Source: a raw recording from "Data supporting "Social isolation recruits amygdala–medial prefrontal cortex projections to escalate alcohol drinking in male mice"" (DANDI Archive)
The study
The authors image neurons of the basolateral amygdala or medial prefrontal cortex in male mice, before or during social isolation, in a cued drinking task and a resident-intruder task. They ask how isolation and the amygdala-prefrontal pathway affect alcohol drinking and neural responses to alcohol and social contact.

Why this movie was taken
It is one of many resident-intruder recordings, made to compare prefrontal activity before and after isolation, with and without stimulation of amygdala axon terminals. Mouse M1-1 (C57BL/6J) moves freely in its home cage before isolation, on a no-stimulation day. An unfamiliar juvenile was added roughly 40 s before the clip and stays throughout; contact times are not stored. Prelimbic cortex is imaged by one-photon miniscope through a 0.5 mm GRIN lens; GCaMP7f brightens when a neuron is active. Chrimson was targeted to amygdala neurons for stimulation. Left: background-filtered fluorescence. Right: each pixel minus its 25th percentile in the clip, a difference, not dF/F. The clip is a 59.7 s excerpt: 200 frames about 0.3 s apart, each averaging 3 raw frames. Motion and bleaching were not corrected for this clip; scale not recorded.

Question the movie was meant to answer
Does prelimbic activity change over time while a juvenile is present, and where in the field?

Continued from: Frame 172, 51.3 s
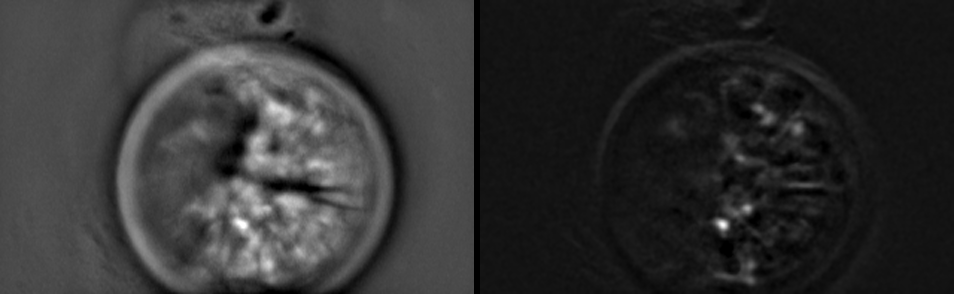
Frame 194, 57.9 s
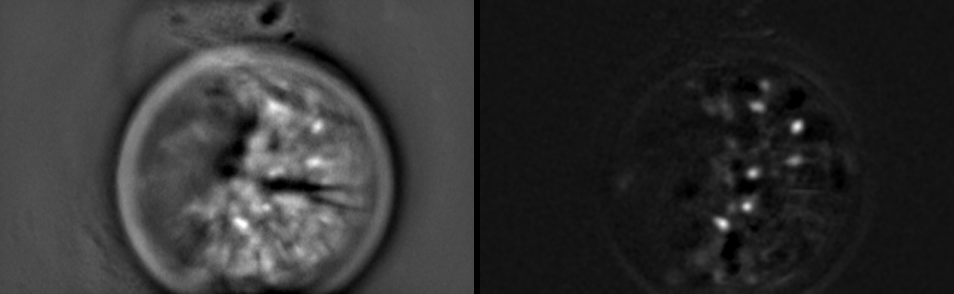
Prelimbic firing builds in sustained bouts on the far side of the vessels, then spreads back to cells above the vessel branch. The provisional spot was the start of real firing: it sits where the compact cell fired from about 6 to 16 s, strengthens by 52.5 s, is brightest from about 53.7 to 55.5 s, then eases by about a third. Vessel streaks stay steady during this rise, and a glow this long needs continued spiking. So this cell has probably resumed after some 30 s near its low level. A second cell, near the upper lens edge, emerges at 52.5 s, peaks near 53.7 s and declines slowly, so similar starts again lead to different time courses.

Below the junction, the reactivated upper member of the original pair eases only slightly, while its smaller neighbour persists. Above the branch, one cell appears at 55.8 s and is strong by 56.7 s, when the recurrent vessel-branch cell begins another bout. Vessel streaks and the lens outline weaken by 57.9 s as the brain shifts, so the upper-group source brightening then is provisional. The juvenile's role remains unknown.

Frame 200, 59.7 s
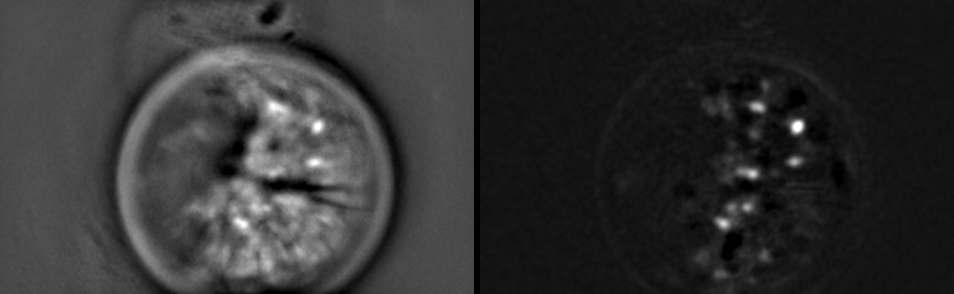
Prelimbic firing strengthens again in the compact cell across the vessels, which reverses its decline from about 58.5 s and is by far the brightest in the field at 59.7 s. The upper-group source, provisional at 57.9 s, also climbs, peaks near 58.8 s and then holds, so it is a separate active cell. Vessel streaks stay weak, so continued spiking explains both rises better than movement.

The vessel-branch cell peaks near 58.5 s and then eases, so it parts from its rising neighbours. Beside the persistent cell above the branch, a neighbour emerges at 59.4 s and is clearer at 59.7 s. Below the junction, the small cell tapers and the pair's upper member holds, while a fainter source between them builds from 58.8 s.

Across the clip, prelimbic activity is a shifting mosaic, mostly outside the dim sector, in which several cells fire repeatedly in bouts lasting about 2 to 15 s at half height. The total also changes: it falls about tenfold to a low near 36 to 39 s and recovers to roughly half. Without contact times, social drive cannot be separated from movement, arousal or ongoing activity.

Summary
Prelimbic neurons integrate many inputs, and when one fires, calcium enters and GCaMP7f brightens until pumps clear it. Here a small, changing set of cells is active at any time, in bouts of about 2 to 15 s at half height. At 0.0 s a neighbouring pair below the vessel junction and a cell near the upper lens edge lead, then decline over several seconds. Firing strengthens in a compact cell across the vessels from about 5 s and at the vessel junction from 12 s. The pair's lower member returns with a small cell beside it at 20 to 28 s, and the dim-sector border and an elongated lens-edge cell dominate from 24 to 29 s. Activity then passes to the junction (30.6 s) and a cluster above the vessel branch (34 to 39 s) as the whole field becomes quiet. It rebuilds below the junction (39.6 to 43.5 s), in the upper group (45 s), in the pair's upper member (51 s) and in the compact cell across the vessels (52.5 s to the end). Several late bouts are thus probably early cells firing again. Slow fades probably reflect tapering firing. Stepwise recruitment, with only occasional paired onsets, suggests largely separate drives to individual cells, although local inhibition could contribute.

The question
Largely answered for time and place, not for cause. Prelimbic activity clearly changes while the juvenile is present. At 0.0 s the pair below the junction and the upper lens edge dominate; at 14.4 s cells around and across the vessels are strong; at 28.5 s the dim-sector border and elongated lens-edge cells lead; at 59.7 s the compact cell across the vessels does, with the upper group. Most of the dim sector stays quiet, perhaps because of poor expression or focus. The amount of activity changes too: summed rise above baseline falls about tenfold from the first 3 s to 36 to 39 s, then recovers to somewhat over half. The fluorescence panel loses contrast and regains it in parallel, and bleaching alone would not reverse. Brain shifts stay within about a pixel and cannot explain this. Background filtering removes any uniform change, so these totals count bright cells rather than mean fluorescence. Three other recordings from this study, one of them with stimulation, swing about three- to eightfold, so large fluctuation is common. Without contact times or a pre-juvenile baseline, the movie cannot show that the juvenile caused any change.

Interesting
1. The same cells return. The small cell beside the pair fires near 6, 23 and 43.5 s, the vessel-branch cell about six times, and the compact cell across the vessels at 6 to 16 s and from 52 s. Confidence is high that the positions repeat and moderate that they are the same neurons. A reusable ensemble is not shown: the overall pattern of the last 6 s resembles that of 6 to 16 s no more than expected after randomly shifting each cell in time. Test: extract traces over the full session and compare coactivity with shifted data.

2. The field falls quiet near 36 to 39 s and then rebuilds. This could reflect a drop in arousal, a change in behaviour, network inhibition or ordinary fluctuation. Confidence is high in the dip, low in any cause. Test: align the full recording with video, pupil or locomotion, and image interneurons alongside.

3. Neighbours sometimes start together, as at the junction around 30.6 s, and the pair's lower member and the small cell beside it overlap twice, at 21 to 28 s and 43.5 to 46 s. Yet the two members of the leading pair go separate ways, with the lower site darker than its low level at the end while the upper one is bright. Shared input with cell-specific gain could explain this. Confidence is low to moderate, since scattered light mixes sources and filtering darkens the surroundings of bright cells. Test: two-photon imaging with synchronised behaviour video, checking whether onsets follow contact, locomotion or arousal.

